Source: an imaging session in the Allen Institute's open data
# Somatostatin cells in a patch of visual cortex fall nearly silent while the mouse goes on detecting changes

About 25 minutes into a visual task, most of the somatostatin interneurons recorded in one patch of a mouse's primary visual cortex stopped answering the pictures on the screen. For eleven minutes their responses stayed at about a tenth of the usual size. The mouse reported all 14 picture changes in that time, as quickly as ever. Then the cells came back, with much the same preferences as before.

The cause is unknown, but the rest of the session offers a clue to why these cells were vulnerable. Sixteen of the 18 recorded neurons were hard to recruit. They responded late, mostly to few pictures, and far better to a film than to flashes. The other two were nearly their opposite: fast, active when the mouse ran in front of a blank screen, and turned down by the film that drove their neighbours hardest. I call them the slow cells and the fast cells. The names describe their responses here and are not established cell types.

## The circuit and the experiment

Other work has shown that somatostatin (Sst) cells gather excitation from many nearby pyramidal neurons and return inhibition, largely onto dendrites. The synapses that excite them start weak and strengthen during a train of spikes, so their inhibition arrives with a delay (shown in somatosensory cortex, for example PMC10601374). Sst cells and a second class of interneuron, the VIP cells, inhibit each other. In visual cortex Sst cells prefer high contrast and VIP cells prefer low contrast (Millman et al., 2020, PMC7591255).

The cells described here lay 290 micrometres deep, near the border of layers 2/3 and 4, in a six-month-old male mouse of the Allen Institute's Visual Behavior project. They carried the calcium indicator GCaMP6f. Activity is given as the percentage rise of fluorescence above rest, an indirect measure of spiking.

For an hour the mouse watched a natural picture flash for 250 ms every 750 ms, and earned water by licking when the picture changed to another of a set of eight. This was its third session with the set. A flash was occasionally left out. Five minutes of grey screen came before the task and five after it, followed by ten repeats of a 30-second film.

The mouse ran for three quarters of the task and was impulsive. It caught 86 of 93 test changes, but it also began licking at 31% of unchanged flashes. Early licks postponed the next change, so a picture typically repeated 38 times. Stray light from the screen confirmed that pictures and recording were aligned to within one imaging frame. That light has been subtracted from the responses, along with the glow of the surrounding tissue. Flash responses quoted below leave out the silent spell unless it is named.

## Sixteen cells respond late and favour the film

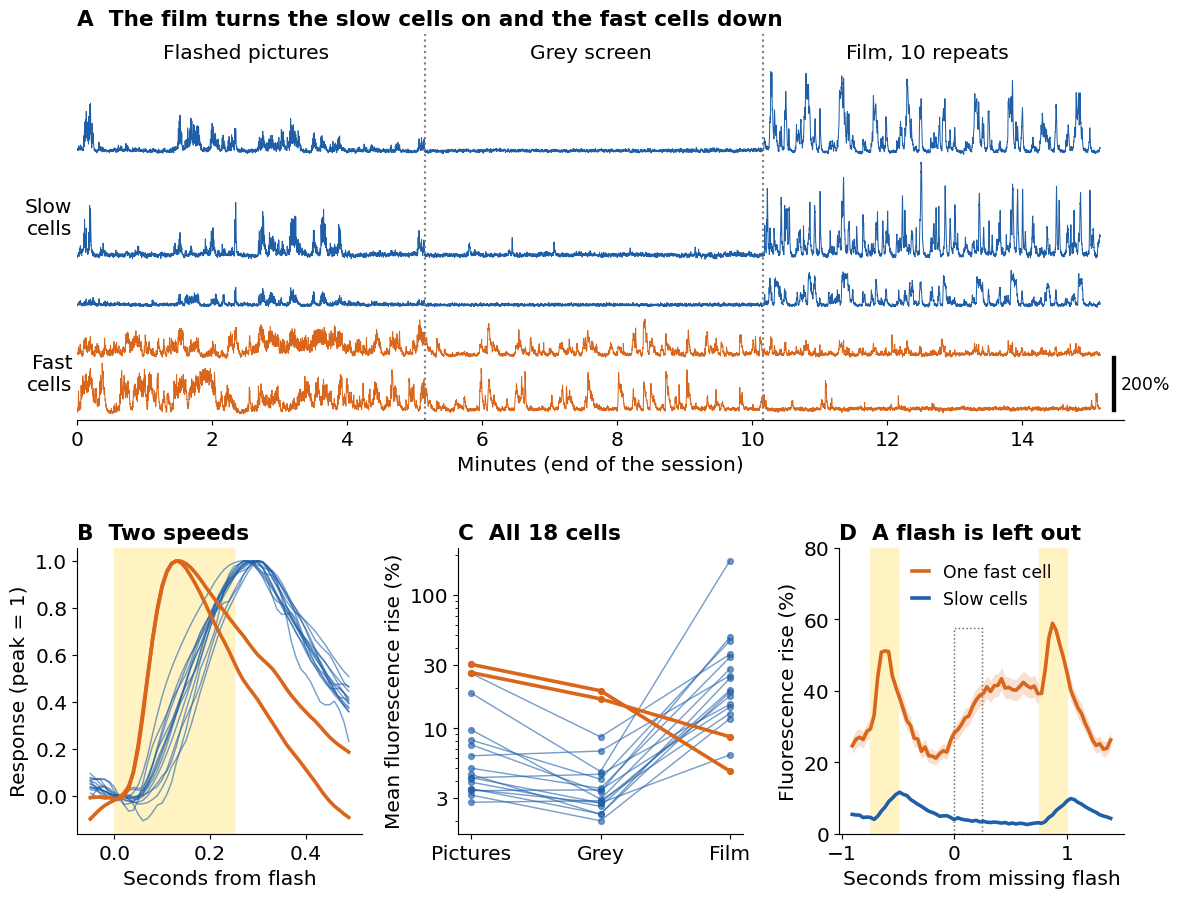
The slow cells reached half of their response a median of 158 ms after a picture appeared. They peaked at 290 ms, when it had already gone (panel B, which omits the two faintest cells; yellow marks the flash). Their signal rose for as long as the picture lasted, which could reflect either growing firing or calcium accumulating under steady firing. On the grey screen they were almost inactive.

The film revealed how much capacity the task had left unused (panels A and C). All 16 were more active during the film. Each cell's best moment in the film gave a response a median of 4.6 times that to its best picture, with a range of 1.3 to 14. In the most responsive cell, fluorescence rose by about 600%. The responses were tied to the scenes: averages of odd and even repeats correlated at 0.78 to 0.96.

Running does not account for the difference. With the mouse standing still, the slow cells averaged 19% above rest during the film and 5% late in the task. With the mouse running, the figures were 49% and 8%.

One plausible mechanism is the strengthening of their input synapses, which rewards sustained pyramidal firing. But the film also moved, came without a task and offered many more scenes to suit a cell than eight pictures did. The indicator exaggerates long bursts too, so the ratio of spike rates may be smaller than the ratio of fluorescence.

## Two cells are fast, and the film turns them down

Both fast cells reached half of their response at 70 ms and peaked at about 130 ms, while the picture was still on. They lay far apart in the imaged field and liked different pictures, so they are not one neuron seen twice. They were also the only cells that were often active in front of the grey screen, chiefly when the mouse ran. Before the task, when it mostly stood still, they too were largely quiet.

One was strongly active, meaning more than 30% above rest, for 53% of the last ten minutes of the task, 23% of the grey period that followed and just 2% of the film. Its suppression held when only running periods were compared, and its few bursts during the film came at moments when the slow cells were nearly quiet. For the other the figures were 37%, 20% and 6%. Its fall below the grey-screen level is less certain, because it overlaps a slow cell and the fall appears only once the surrounding glow is subtracted.

The first cell became more active when a flash was left out (panel D). Its fluorescence climbed by 18 percentage points across the gap, mainly when the mouse was running, and no lick was needed. The slow cells as a group simply faded, and the second fast cell rose only slightly. The climb began shortly before the missing flash was due, and a small version preceded ordinary flashes. It therefore need not signal surprise. Recovery from inhibition left by the previous picture would look the same.

Ramping through omissions is a known habit of VIP cells in this task (Garrett et al., 2020, PMC7043888), which makes it unexpected in an Sst mouse. Short latency suggests another identity. This genetic line also labels some fast-spiking parvalbumin cells: 6 to 10% of labelled neurons in most cortical layers, though only about 3% in layers 2/3 of visual cortex (Hu et al., 2013, PMC3857604). The fast cells could be such strays or an unusual Sst subtype. My guess is that the slow cells inhibit them, which would explain their low activity during the film. No connection was measured.

## The slow cells drop out and detection survives

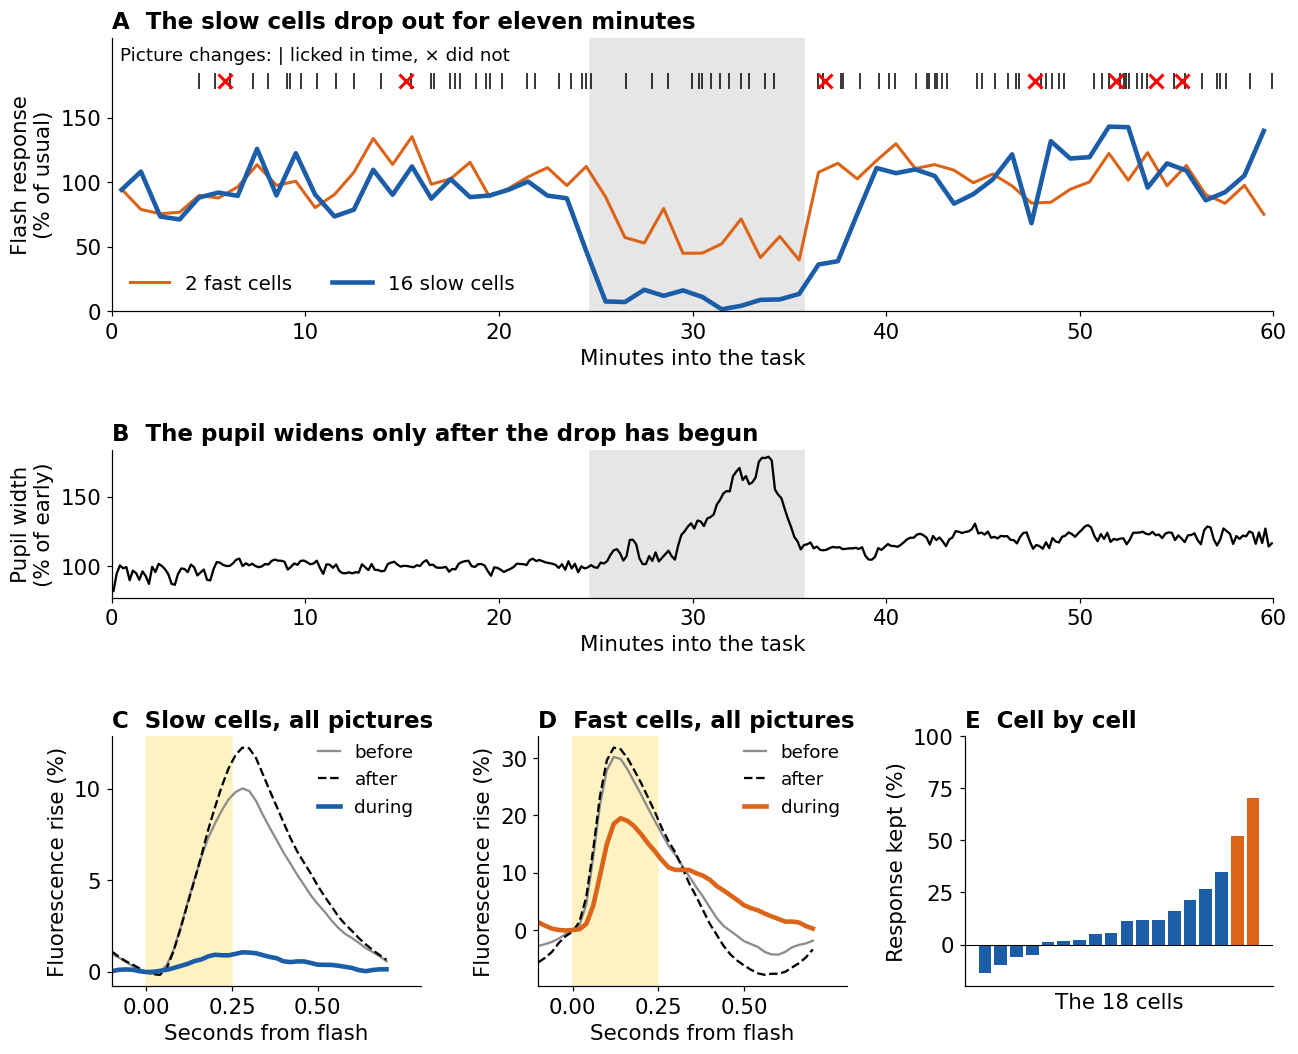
From about minute 25 to minute 36, the slow cells gave 11% of their usual response to the same pictures (95% interval, 8 to 15%). Elsewhere in the task, eleven-minute stretches ranged from 87 to 107%. Thirteen of the 16 cells kept less than a fifth of their response. Away from the fast cells, the flash-evoked glow of the surrounding tissue all but vanished too. It comes from labelled axons and dendrites, so the loss probably extended beyond these cell bodies. Recovery took about two more minutes.

Ordinarily, a single flash's pattern across the slow cells identified the picture 54% of the time. During the spell the same readout scored 13%, which is chance. The two fast cells were weakened much less, keeping 70% and 52% of their peak responses. Each still answered one favoured picture in full and the rest at about 45%. Visual signals were still reaching this piece of cortex.

The mouse licked at 14 of 14 changes in the spell, compared with 72 of 79 outside it. Its median reaction times were 412 and 396 ms, with no reliable difference. Guessing is an unlikely explanation: after a comparable wait, it licked at only 54% of unchanged flashes in the spell. Normal responses in these particular Sst cells were evidently not needed to report such large changes. Fourteen trials cannot exclude a subtler deficit.

Several dull explanations fail. The cells' resting brightness stayed at about 99% of its earlier value and the tissue moved no more than usual, so the microscope had not lost them. The response was still only 12% on flashes when the mouse was running with its eye open. Allowing for gaze direction did not restore it. The pupil eventually swelled to 1.8 times its earlier width, which could mean intense arousal or less light reaching the retina. Yet in the first 45 seconds the pupil was normal and the response was already below a fifth.

The cause remains unknown. My preferred guess is that something, perhaps a film of secretion, degraded the image in the eye. The fast cells responded 12 to 18 ms later during the spell, as expected for weaker contrast. The spell also ended after a minute in which the mouse stopped, jostled the wheel and narrowed its eye, as if grooming. Cells that need high contrast would be the first to fail behind a clouded eye. Against this, an earlier bout of the same behaviour brought no recovery. A change of brain state that engaged VIP cells and so inhibited the Sst cells is also possible. The one fast cell's omission ramp disappeared during the spell as well.

## Some cells mark a change and others build up with repetition

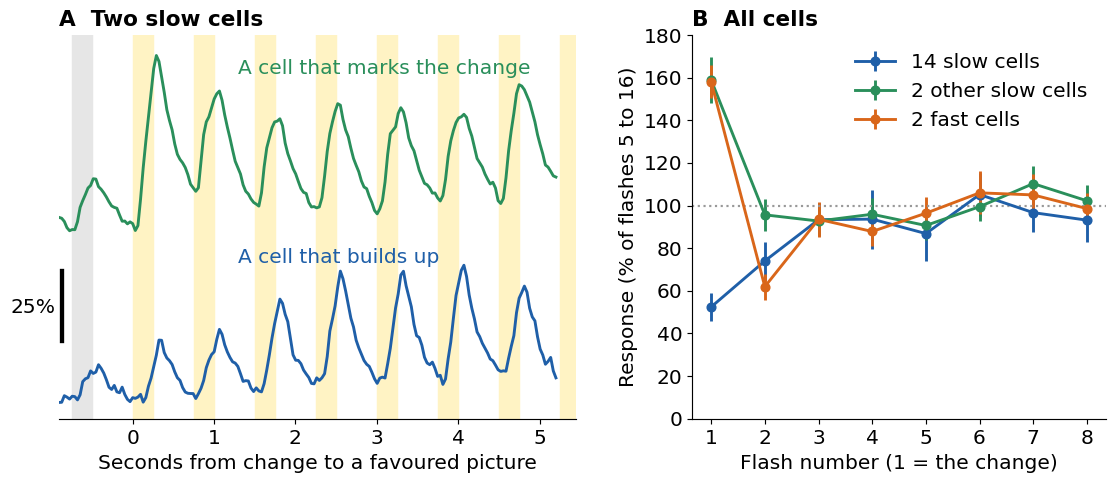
Visual neurons commonly respond most to a new stimulus and then adapt. Four cells here did so clearly. The two fast cells and two of the slow cells each answered the changed picture about 1.5 to 1.9 times as strongly as its later repeats.

Six slow cells reliably did the reverse, and they dominate the average of the remaining 14. Across 80 changes, that group's first response was 52% of the level reached on flashes 5 to 16 (95% interval, 41 to 63%), or about 70% if less of the surrounding glow is subtracted. The second was 74% and the third 93%. I drew this grouping after seeing the responses, but each cell's tendency was similar in odd and even changes (correlation 0.79 across cells). Across all 16 slow cells the opposing tendencies nearly cancel, giving 86%.

The mouse brakes and licks at a change, which might itself weaken the response. When it braked and licked at an unchanged picture, though, these cells kept 82% of their response, so the action explains only part of the deficit. Nor does the build-up seem to be calcium piling up from flash to flash. After an omission had given fluorescence time to fall, the returning picture drew a nearly full response. The gain was tied to the particular picture and largely survived a gap of 1.25 seconds.

In other work, Sst activity grows as a grating becomes familiar over days, and the signs of familiarity take a few seconds of viewing to emerge (Hayden et al., 2021, PMC8287992). The build-up here may be a relative of that effect. It could arise from slow strengthening of the synapses that one picture uses, or from a brief burst of VIP inhibition at the change. Either would leave pyramidal dendrites less inhibited by these particular cells for the first second or so of a new picture.

Unexpectedly, a cell's response to change predicted its fate in the silent spell. The more it favoured the first flash, the more response it kept (rank correlation about 0.8 across all 18 cells, and slightly less among the slow cells alone). The two slow cells that marked changes were also the two best slow survivors, keeping 27% and 35%. The population may thus form a gradient from easily driven, adapting cells to reluctant cells that build up.

## Picture preference is sharp and moves with the eye

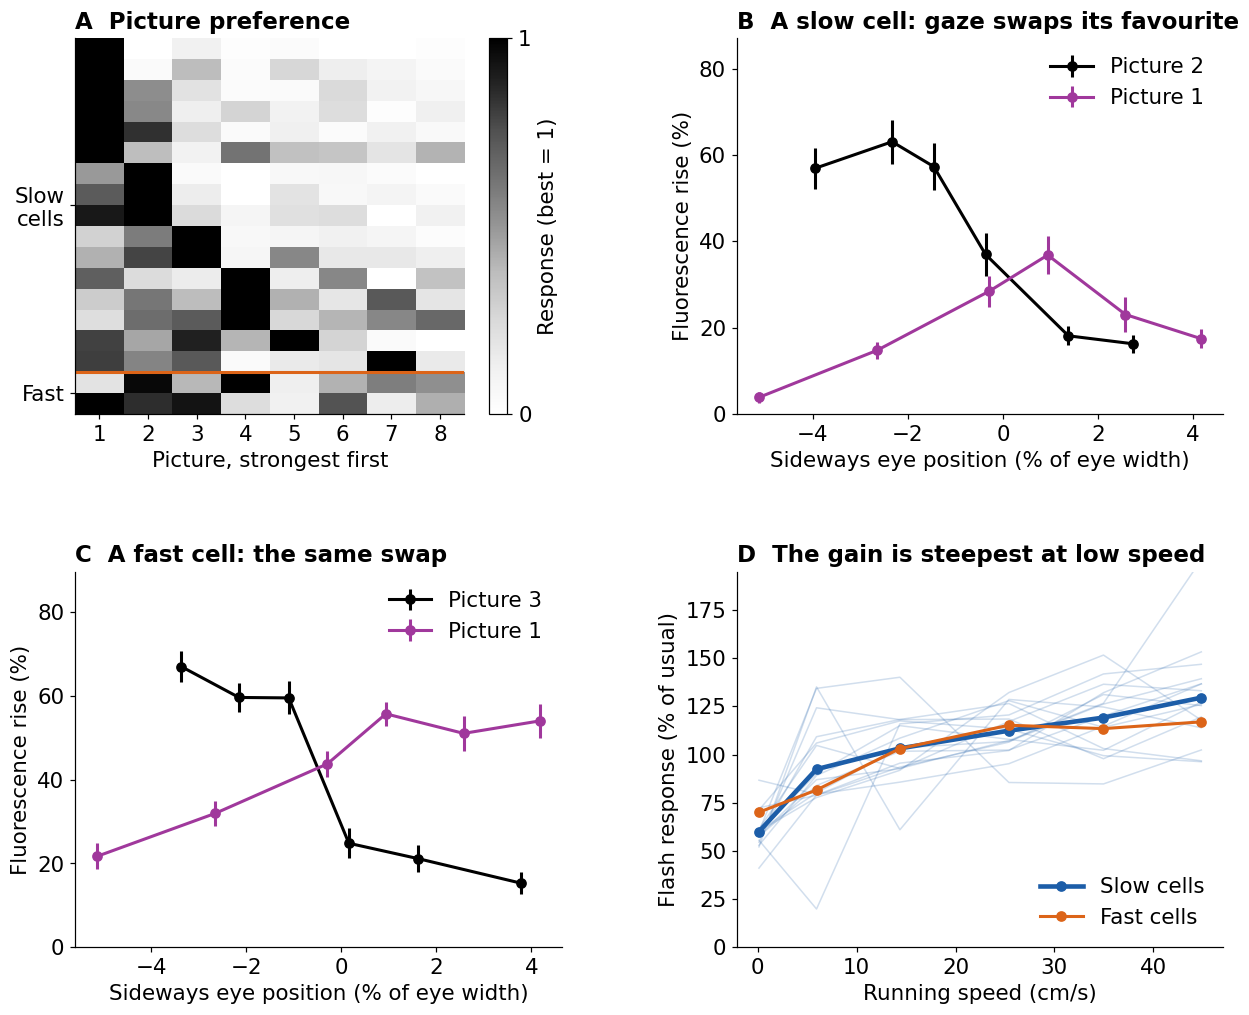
Cells that pool many neighbours might be expected to respond to everything. These did not. All 18 distinguished among the pictures, and in 10 of the 16 slow cells only one or two pictures reached half of the best response (panel A), a sharpness that the indicator may exaggerate. Preferences overlapped: one picture was the favourite of six slow cells. On average it drove the slow cells to 74% of their best, while the weakest picture managed 15%. The mouse found both easy, detecting 9 of 10 changes to the strongest picture and 13 of 13 to the weakest.

A cell's favourite also depended on where the eye pointed. One slow cell responded to one picture with a 56% rise when the eye lay to one side, and with 15% when it lay to the other. Its response to a second picture went the opposite way, from 9% to 23% (panel B). A fast cell showed a similar swap (panel C). The favourite differed between the two eye positions in 11 of 18 cells, where chance would typically give four or five.

Slow drift cannot explain this. At more than 100 gaze shifts made while the same picture kept flashing, responses jumped in the direction predicted from other runs of that picture (correlation about 0.4; shuffled pairings reached about 0.1 at most). In the median cell, picture identity predicted 21% of the flash-to-flash variance in held-out trials. Adding eye position raised that to 27%, but only if its effect was allowed to differ between pictures.

The likely mechanism is plain retinal geometry. An eye movement slides a different part of the scene over the region that this patch of cortex serves. These Sst cells appear to report particular local features, and part of what looks like noise in their responses comes from the mouse looking elsewhere.

## Running amplifies the slow cells but barely drives them alone

The slow cells' flash responses were roughly twice as large during running as at a standstill. The factor ranged from 1.4 to 3.1 between cells and was individually reliable in 12 of the 16. None was weakened overall. Part of the difference may lie in the eye, which was narrowed or blinking on half of the standing flashes. The median factor fell from 2.0 to 1.6 with the eye open, and to 1.7 after allowing for eye position. About half of the gain came with the first steps (panel D above). Responses were 60% of their usual size at rest, 92% at 2 to 10 cm/s and 130% above 40 cm/s.

On the grey screen after the task, running shifted no slow cell by more than about 3 percentage points in either direction, although a single short walk before the task lifted three of them by 6 to 13 points. After the task, running raised the two fast cells by 15 and 21 points. It also enlarged their flash responses, by factors of 1.7 and 1.4. Movement could thus activate the fast cells without any picture, while the slow cells mostly needed a visual response for it to act on.

This argues against a simple scheme in which running recruits VIP cells and thereby shuts Sst cells down. It agrees with reports that running increases Sst responses during visual stimulation (Pakan et al., 2016, PMC5030095; Dipoppa et al., 2018, PMC5946730). The latter study also found that running raised most Sst cells on a grey screen, which was weak and inconsistent in the slow cells here. The indicator may have missed sparse spikes. The gain is probably inherited from pyramidal neurons, whose own visual responses are known to grow during running.

## What the session suggests

One idea covers most of these observations: the slow cells have a high threshold for local excitation. The right feature in the right place, a film, running and, for some cells, repetition would each carry them further above it. A partial loss of drive could then take nearly all of them below it at once. The inhibition they supply would mark strong, sustained activity in the surrounding cortex, and different cells would supply it when a picture is new and when it has repeated.

That is an interpretation of 18 cells in one mouse on one day, with no recording of the pyramidal or VIP neurons around them. The indicator has a threshold of its own, which can make a weakly firing cell look silent. What the session does show is that neighbours bearing the same genetic label can respond in opposite ways to a film and to a change, and that most of them can lose their visual responses for minutes while the animal keeps performing.

